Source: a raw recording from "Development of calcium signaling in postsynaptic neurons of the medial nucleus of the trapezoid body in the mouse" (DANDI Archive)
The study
The authors image calcium in neurons of the medial nucleus of the trapezoid body (MNTB), a relay of glycinergic neurons in the auditory brainstem, each driven by a giant glutamatergic synapse, the calyx of Held. Slices come from mice aged one day to three weeks, spanning hearing onset at about day 12, and receive transmitter receptor agonists or trains of electrical stimuli, to ask how calcium signalling changes with age.

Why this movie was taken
It is one recording of many, from a female mouse at postnatal day 14, with electrical stimulation at 100 Hz; the same session also has 10 and 50 Hz files. Widefield fluorescence of GCaMP, brighter when calcium rises. Left: fluorescence, fixed contrast, not corrected for bleaching. Right: dF/F against each pixel's running 40 s median after removing a linear trend (dark grey no change, black -2.8%, white +8.4%), so slow or lasting changes are reduced. There, paired light and dark edges suggest tissue movement; horizontal bands or uniform shifts may be optical. 97 frames about 2 s apart, 0 to 192.4 s (every second raw frame, 31-223 of 240; pixels binned 4x4); brief events may be missed. No motion correction. Stimulus times and scale are not recorded. Nobody chose it for what it shows; it may be uneventful.

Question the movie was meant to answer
Does calcium in MNTB neurons change during 100 Hz electrical stimulation at this age, and if so in which cells and when?

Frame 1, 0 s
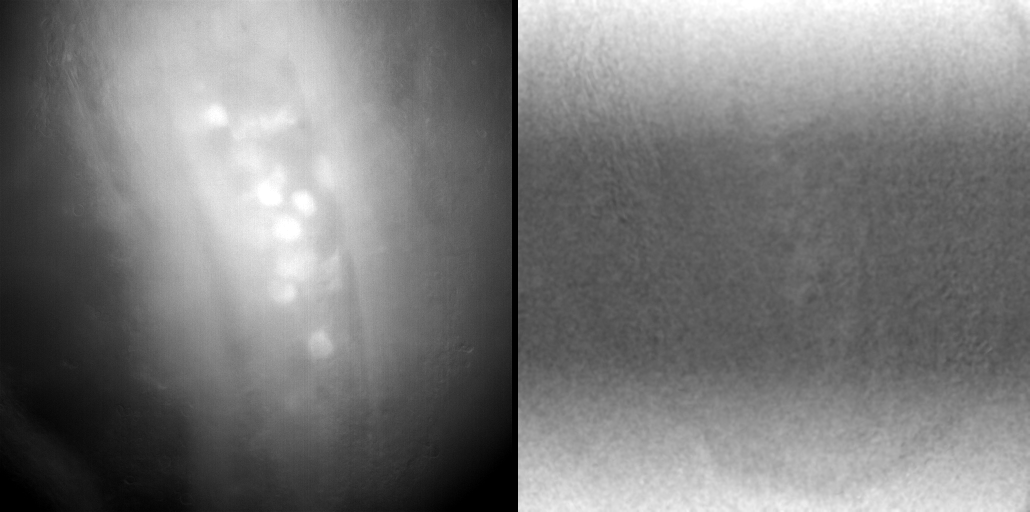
The principal neurons of the MNTB sit here in a slice of auditory brainstem, about ten GCaMP-filled somata clustered in a strip against a diffuse glow, probably from out-of-focus cells and neuropil. In the intact circuit, each neuron is driven by one calyx of Held, a giant glutamatergic terminal from the contralateral cochlear nucleus, and turns that excitation into precisely timed glycinergic inhibition. Other work on this synapse describes spikes in the calyx shortening sharply between hearing onset at about day 10 to 12 and maturity at day 16 to 18 (PMC2794261), a change in the neurons' NMDA receptor subunits after onset (PMC5541344), and the calcium pump PMCA2 in their somata, where it probably helps clear calcium (PMC5304411). At day 14, each spike may therefore leave less calcium than in a younger cell. The 100 Hz train tests whether calcium entering through voltage-gated channels and glutamate receptors still outpaces buffering and extrusion enough to build up in the soma.

For now the neurons show no clear calcium response: none of the bright somata has a matching cell-shaped signal in the dF/F map, whose broad bands cross cells and empty tissue alike and so are probably optical. The somata's brightness alone cannot separate high resting calcium from strong GCaMP expression, and neurons with little indicator or low calcium could lie unseen among them.

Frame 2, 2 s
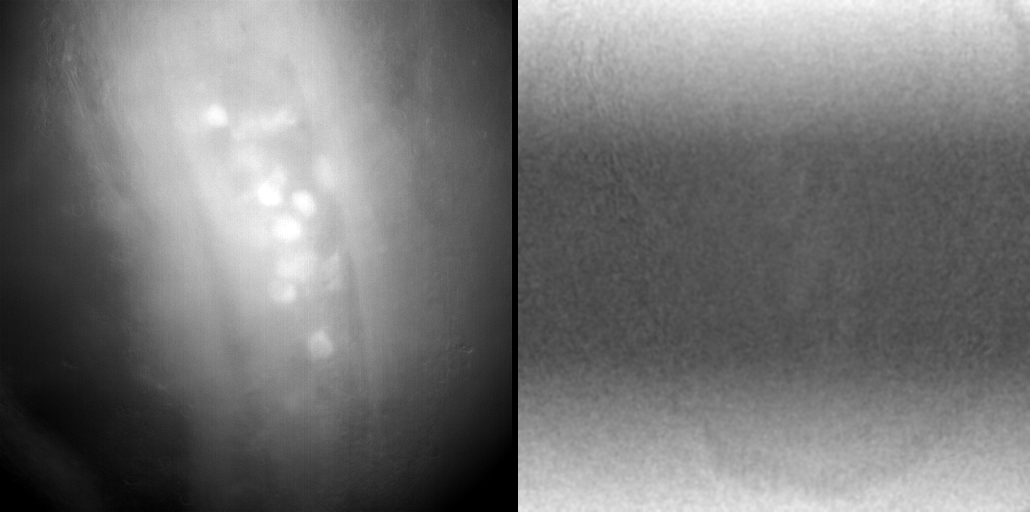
The MNTB neurons show no sign of calcium entry over these two seconds: their somata fade by about 1% or less, as the surrounding glow does, and none gains a cell-shaped signal in the dF/F map. The map's slight overall darkening spans the cell strip and the cell-free tissue together, so it is probably bleaching or lamp change and not calcium leaving the neurons.

A soma that fades only with its surroundings fits calcium entry and extrusion in balance, as in neurons that are not being driven, though stimulus times are unknown. It does not prove silence. A single action potential probably raises somatic calcium only briefly and modestly, so sparse spiking could pass unseen by GCaMP in widefield, between frames 2 s apart. The brightest somata are also partly clipped in the raw view, so only the dF/F map can speak for them. A sustained 100 Hz train would be easier to catch, because calcium from successive spikes should pile up and GCaMP's slow decay would prolong the signal. This interval therefore serves best as a provisional baseline.

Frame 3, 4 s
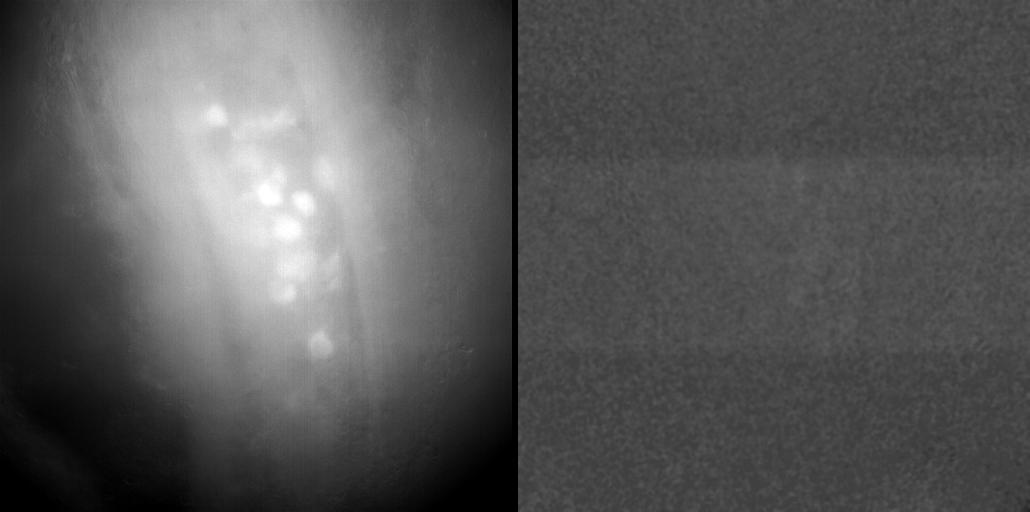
The MNTB neurons still show no calcium response that can be told apart from background: the central somata fade by well under 1%, with their surroundings, and none stands out as a cell-shaped rise in the dF/F map. The broad bands at the slice's edges have faded within 2 s, across cells and empty tissue alike, which supports the earlier reading that they were optical; the uppermost soma, which lay in one, dims with it by about 3%.

The map does hold a very faint, diffuse lightening along the strip of somata, also hinted at 2 s. It could reflect slightly higher calcium in the cells and their surrounding neuropil, but it is close to the noise, has no somatic outlines and may be left over from fast early bleaching, so I would not call it activity. If a 100 Hz train were driving these calyces now, the postsynaptic neurons should probably show discrete somata brightening together. Their absence suggests either that no train is under way or that any calcium rise is too small to detect here.

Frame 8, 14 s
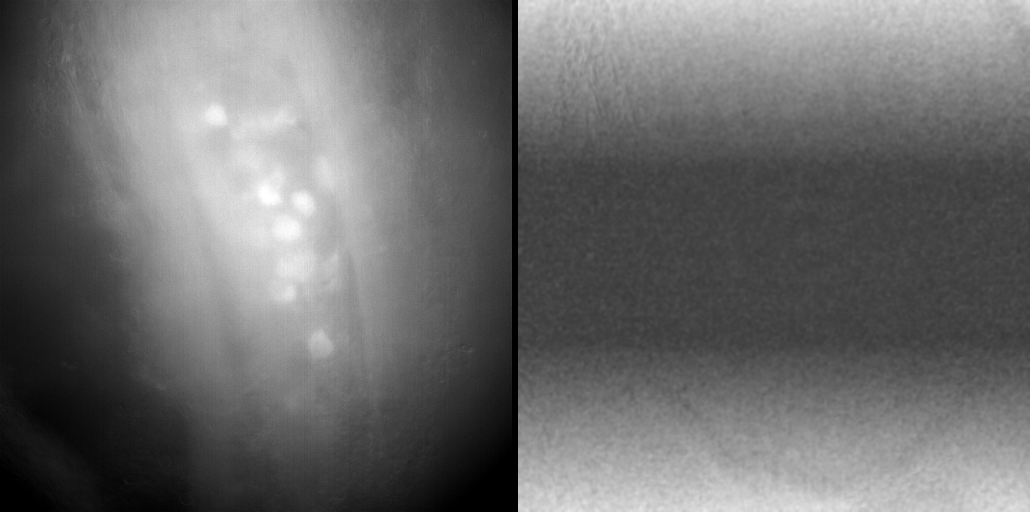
The MNTB neurons hold their calcium steady through these ten seconds, with no soma showing a filled, cell-shaped rise in the dF/F map. Around 8 to 10 s, several somata carry faint paired light and dark edges, as do fibre-like structures in tissue well away from them. Calcium entering a neuron should brighten its whole soma rather than one rim, so the slice probably shifted slightly and then settled back. The diffuse lightening noted along the strip at 4 s has gone by 14 s, and small displacement could have contributed to it.

The strong brightening at 14 s spans cells and cell-free tissue alike in two bands, leaving most of the somata in an unchanged middle zone, so it is probably optical. Nothing here suggests that a 100 Hz train has loaded these neurons with calcium. They may be unstimulated, or a train may be evoking too little somatic calcium to detect; without stimulus times, this movie cannot yet separate the two.

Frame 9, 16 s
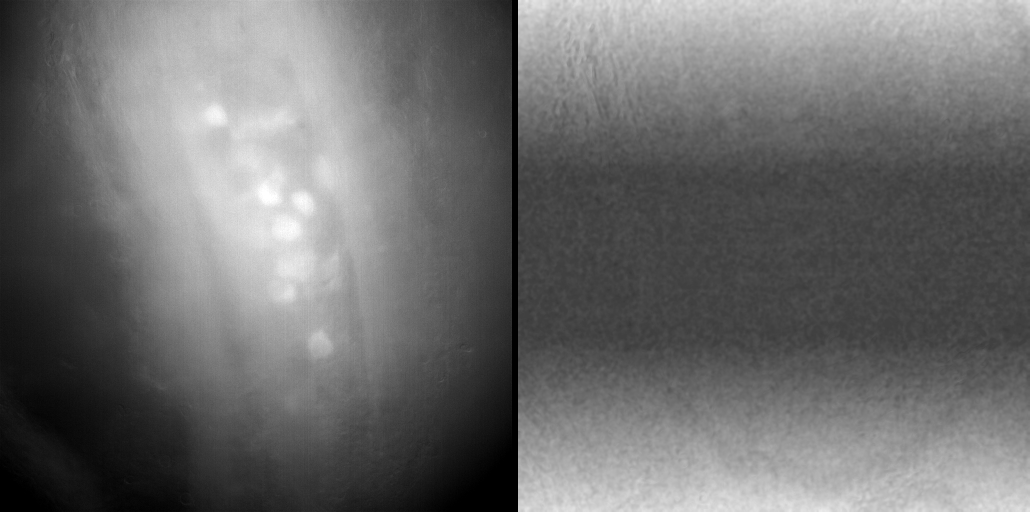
The MNTB neurons show no calcium response over these two seconds. Most of the somata lie in the unchanged middle zone of the dF/F map, and none emerges there as a filled, cell-shaped rise. The uppermost cells sit within one of the brightened bands, but they gain no more than the tissue around them, so that increase probably isn't their own calcium.

The bands have now lasted across two sampled frames with nearly the same borders, still crossing cells and empty tissue alike, so their persistence does not make them physiological. Fine paired edges along the fibre-like tissue beside the strip are slightly stronger, probably because the slice has shifted a little again.

If a 100 Hz train had begun by 14 s, calcium should probably have kept accumulating in driven somata and become easier to see by now. Its absence modestly favours undriven cells, although a weak response or ineffective recruitment of the calyx axons remains possible.

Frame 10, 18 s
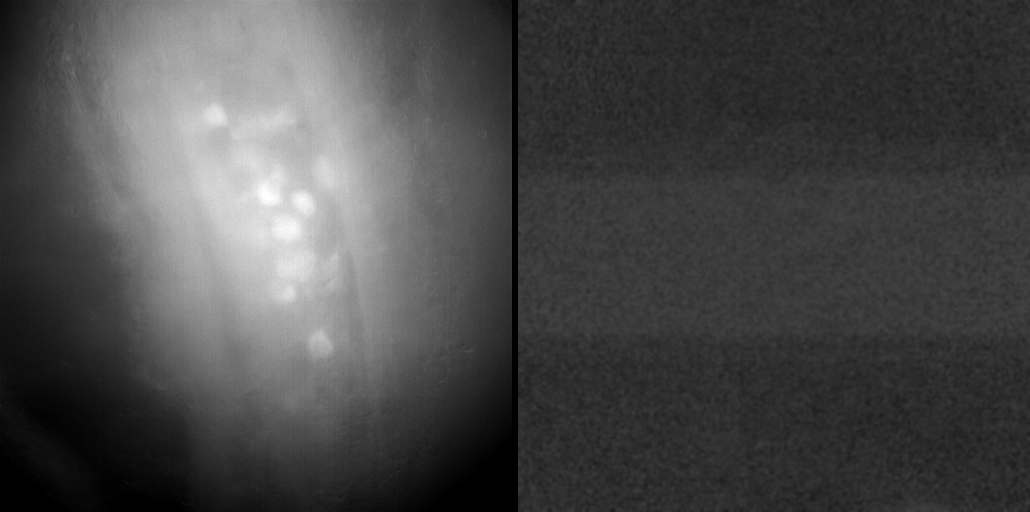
The MNTB neurons still show no calcium rise: the central somata fade by about 1% along with their tissue, and none shows a filled rise in the dF/F map, nor a decaying remnant of one. The bright bands of 14 to 16 s have collapsed to slightly below baseline within one sampled interval, in cells and cell-free tissue alike. Their straight borders nearly persist with the contrast reversed, which no arrangement of neurons or calyces would produce. This strengthens the optical reading, probably uneven illumination during camera readout.

With the bands gone, the uppermost somata, earlier hidden within one, can be judged better, and they look no different from their surroundings. Had a 100 Hz train loaded them with calcium during the bands, extrusion and GCaMP's decay would probably have left some cell-shaped afterglow, though a small or quickly cleared response could be missed. The paired edges along the fibre-like tissue have also faded, so the slice probably settled back. This remains a provisional baseline.

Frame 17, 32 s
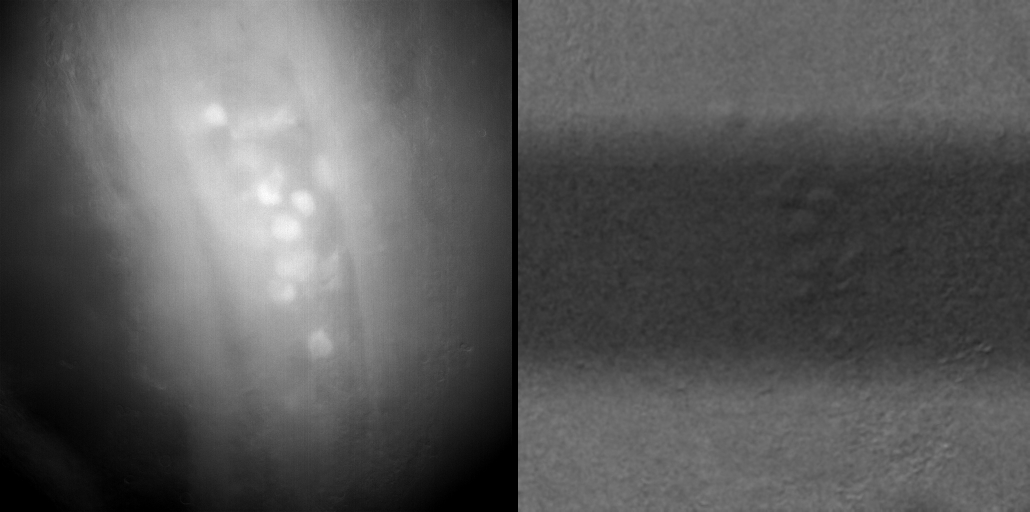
The MNTB neurons show no calcium entry between 18 and 32 s, although their slice is nudged twice. At 24 to 26 s the uppermost, central and lowest somata gain light upper and dark lower edges, and fibre-like tissue away from the cells gains the same relief; all of it is gone by 28 s. At 32 s several central somata become faintly visible in the dF/F map again. This is probably not calcium entry either: the light patches sit on the same side of each soma, toward its upper rim, with darker edges beside them, and the fibre-like tissue again shares the relief. Small upward shifts of the whole slice explain both episodes, whereas calcium filling a soma should brighten its full outline. A very weak rise hidden beneath the movement can't be excluded. If present, it should persist or decay within the cell outlines, while displacement edges should reverse or vanish.

The strong bands at 32 s again cross cells and empty tissue alike, as at 14 s, so they give no evidence of synaptic drive. A 100 Hz response therefore remains undetected.

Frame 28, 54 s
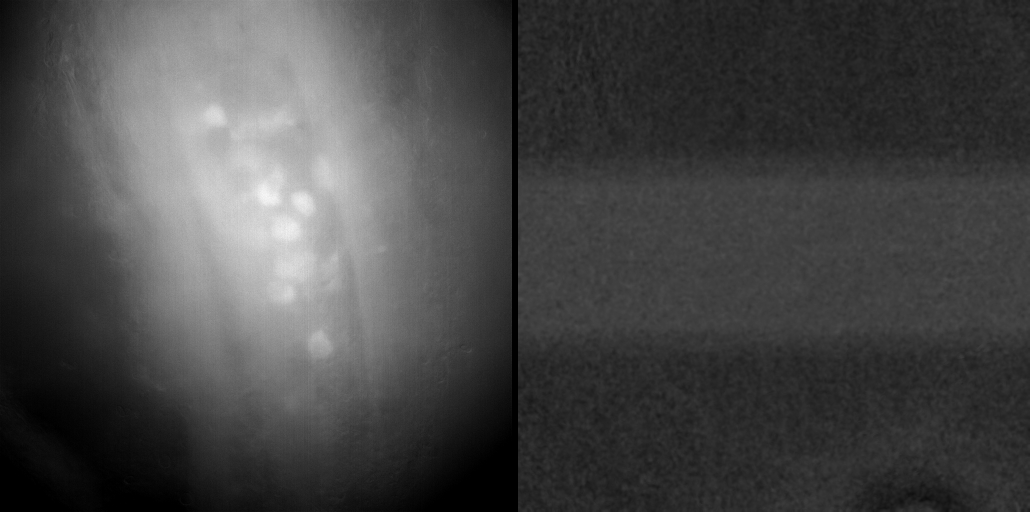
The MNTB neurons still show no calcium response between 32 and 54 s, and the test set at 32 s now favours movement. The faint patches on the central somata have vanished by 36 s, with no afterglow inside the cell outlines. When relief returns at 42 to 44 s, those somata carry dark upper patches, and fibre-like tissue away from them again shows edges. By 46 s it has largely faded from the somata. Calcium loading would be expected to leave filled somata that dim gradually, so the slice probably shifted and settled.

The bands of 48 to 50 s and their reversal at 52 to 54 s repeat the earlier optical pattern, while the central somata, in the middle zone, show nothing of their own. The running baseline could hide a slow rise, but in raw fluorescence the somata only fade slowly along with the tissue. The neurons are therefore either not being driven or keep somatic calcium below detection; without stimulus times, this isn't evidence that day 14 neurons fail to respond at 100 Hz.

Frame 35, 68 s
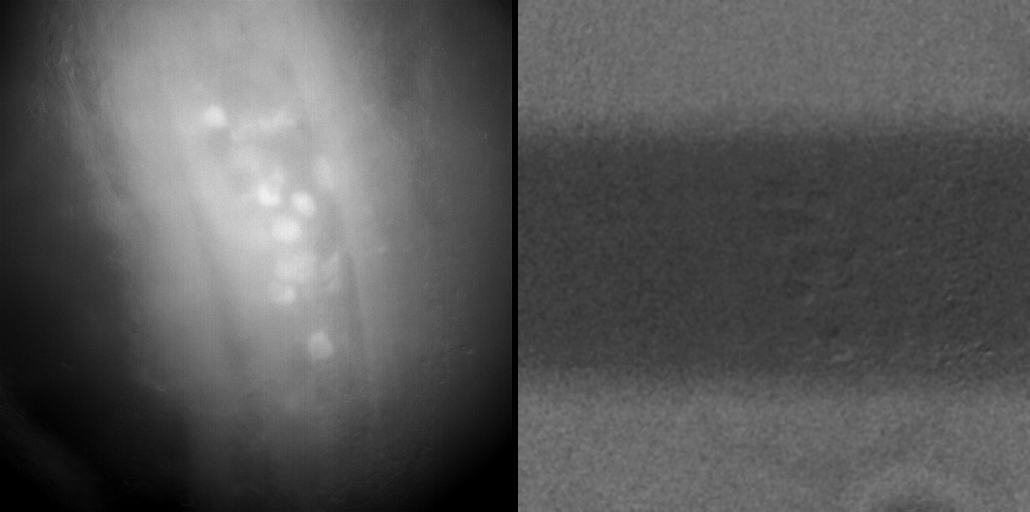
The MNTB neurons keep their calcium steady through 66 s, and at 68 s the lower somata in the strip gain faint relief without filling. The lowest cell is darker along its upper edge and lighter below, roughly opposite to the upper-rim lightening at 32 s. Calcium entering through channels would raise the signal throughout a soma, so a reversed edge fits the slice shifting the other way. Fibre-like tissue beside the strip takes on similar texture in the same frame, which supports this.

The bands flip from bright at 64 s to dark at 66 s and bright again at 68 s, in cells and cell-free tissue alike, so they still say nothing about synaptic drive. The central somata in the middle zone follow none of these reversals. A 100 Hz train that loaded the neurons should probably have left calcium building up or decaying across neighbouring frames. None is visible, though a small or brief response could be missed.

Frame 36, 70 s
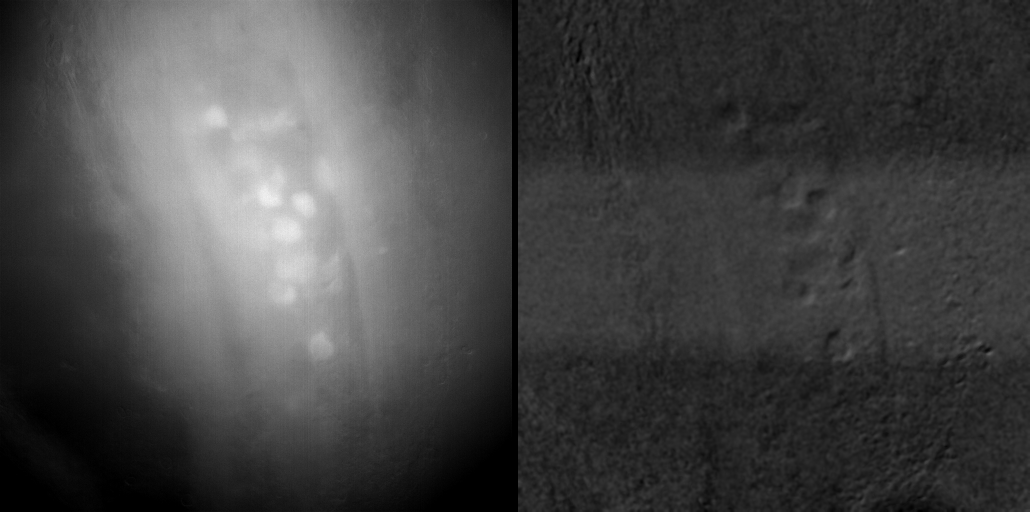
The MNTB neurons are being displaced with their slice, and show no sign of loading with calcium. Nearly every visible soma, from the uppermost cell to the lowest, now has a dark upper-left edge and a light lower-right edge, continuing the relief that began at 68 s. The dark cleft beside the strip and fibre-like tissue on both sides take on edges in the same frame, so the whole tissue probably moved slightly down and to the right, perhaps with perfusion flow or mechanical drift.

Calyces driven together at 100 Hz could also engage many neurons at once, but calcium would fill each soma and wouldn't outline non-cellular structures. No soma clearly brightens in raw fluorescence either. This is the strongest relief at the somata so far, so a small calcium rise could be hidden beneath it; filled somata persisting after the slice settles would reveal one.

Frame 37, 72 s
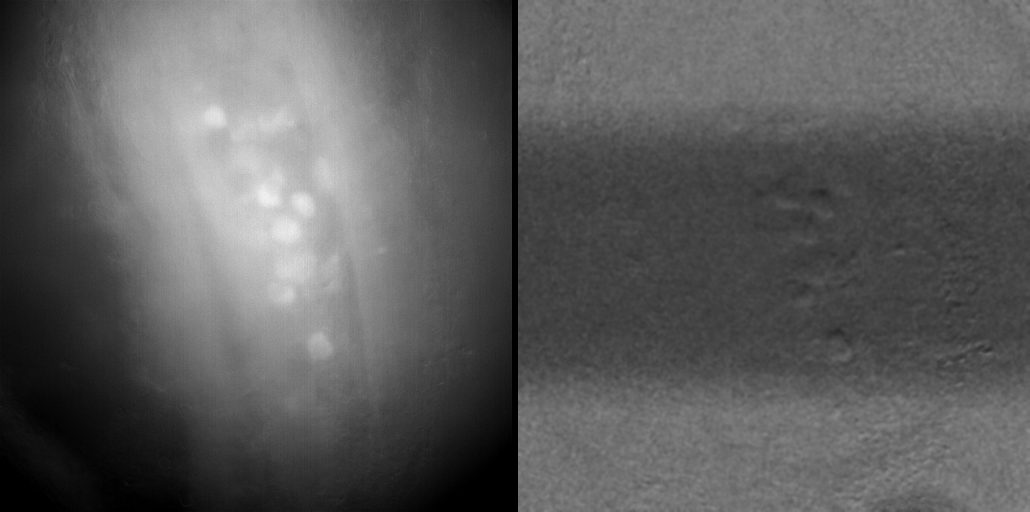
The MNTB neurons still show no calcium loading as their slice begins to settle. The relief on the somata is weaker than at 70 s, and the dark line along the cleft beside the strip has gone. Several central somata and the lowest one keep dark upper and light lower edges, so the sideways part of the shift has reversed while the downward displacement remains nearly whole. Fibre-like tissue away from the cells still carries edges too.

The partial settling begins to answer the question left at 70 s: somata loaded by a 100 Hz train should emerge as filled shapes as the edges fade, and the central ones do not. The lowest soma is the least certain, because a faint lightening reaches inward from its lower rim. Its dark upper cap and unchanged raw brightness favour residual movement, but a small rise in that one cell can't be excluded. The reversed bands again cross cells and empty tissue alike.

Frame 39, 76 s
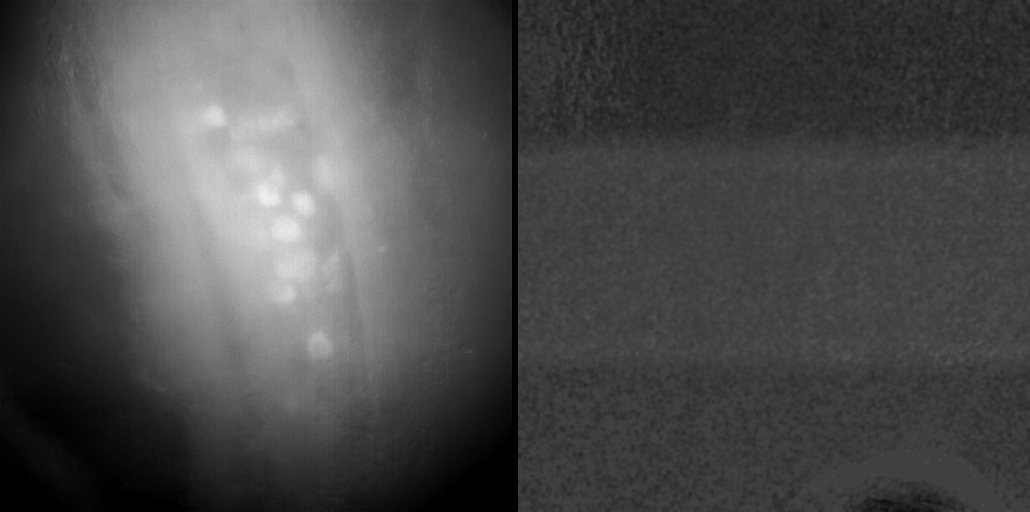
The MNTB neurons return to a flat baseline as the slice settles, with no calcium signal left behind. Relief on the central somata fades to a trace by 74 s and is gone by 76 s, when their strip is indistinguishable from the tissue around it. The lowest soma, left uncertain at 72 s, also loses its light lower rim without filling, so that lightening was probably movement. GCaMP's decay could have cleared a small rise in 4 s, but a strong, sustained load from a 100 Hz train should probably have left some afterglow.

The uppermost soma lies in a band that darkens at 76 s together with cell-free tissue, so its dimming is probably optical and not calcium extrusion. The dark patch at the slice's lower margin persists where no somata are visible, and gives no evidence about these neurons. Whether they are undriven or responding below detection stays unresolved.

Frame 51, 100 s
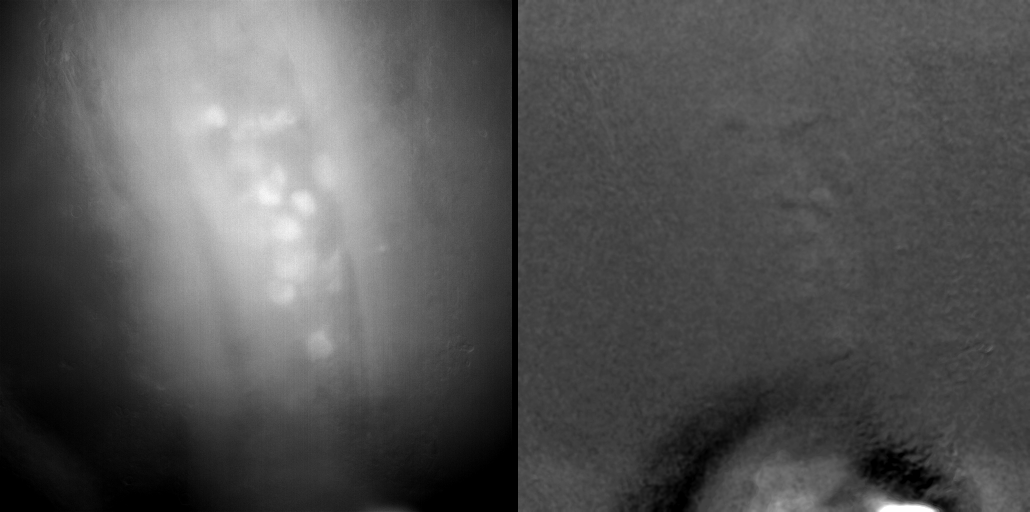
The MNTB neurons begin to brighten together here, the first candidate for a calcium rise. Fluorescence stops its slow decline at about 82 s and turns upward across the tissue, with a step of about 1% at 92 s in cells and cell-free tissue alike. From then the somata pull ahead: allowing for movement, the margin by which central and lower somata outshine their surroundings is about 4 to 9% larger by 100 s, across whole somata and not single rims. Calcium building up during a 100 Hz train could do this, with neuropil and deeper cells giving the diffuse lightening along the strip. Yet the cleft and fibre-like tissue gain contrast alongside, so a change in focus or light path remains as good an explanation. Edges at 84 to 90 s and again at 98 to 100 s show the slice shifting slightly as well.

Beyond the lowest soma, an arc looks bright in the map from 78 to 94 s, but the raw light there only holds its earlier level, then falls by about 5% relative to nearby tissue between 92 and 96 s. A bright patch enters at the margin at 94 s. Together these suggest an out-of-focus object moving in and shading the tissue, perhaps an electrode or bubble; any link to stimulation is unknown.

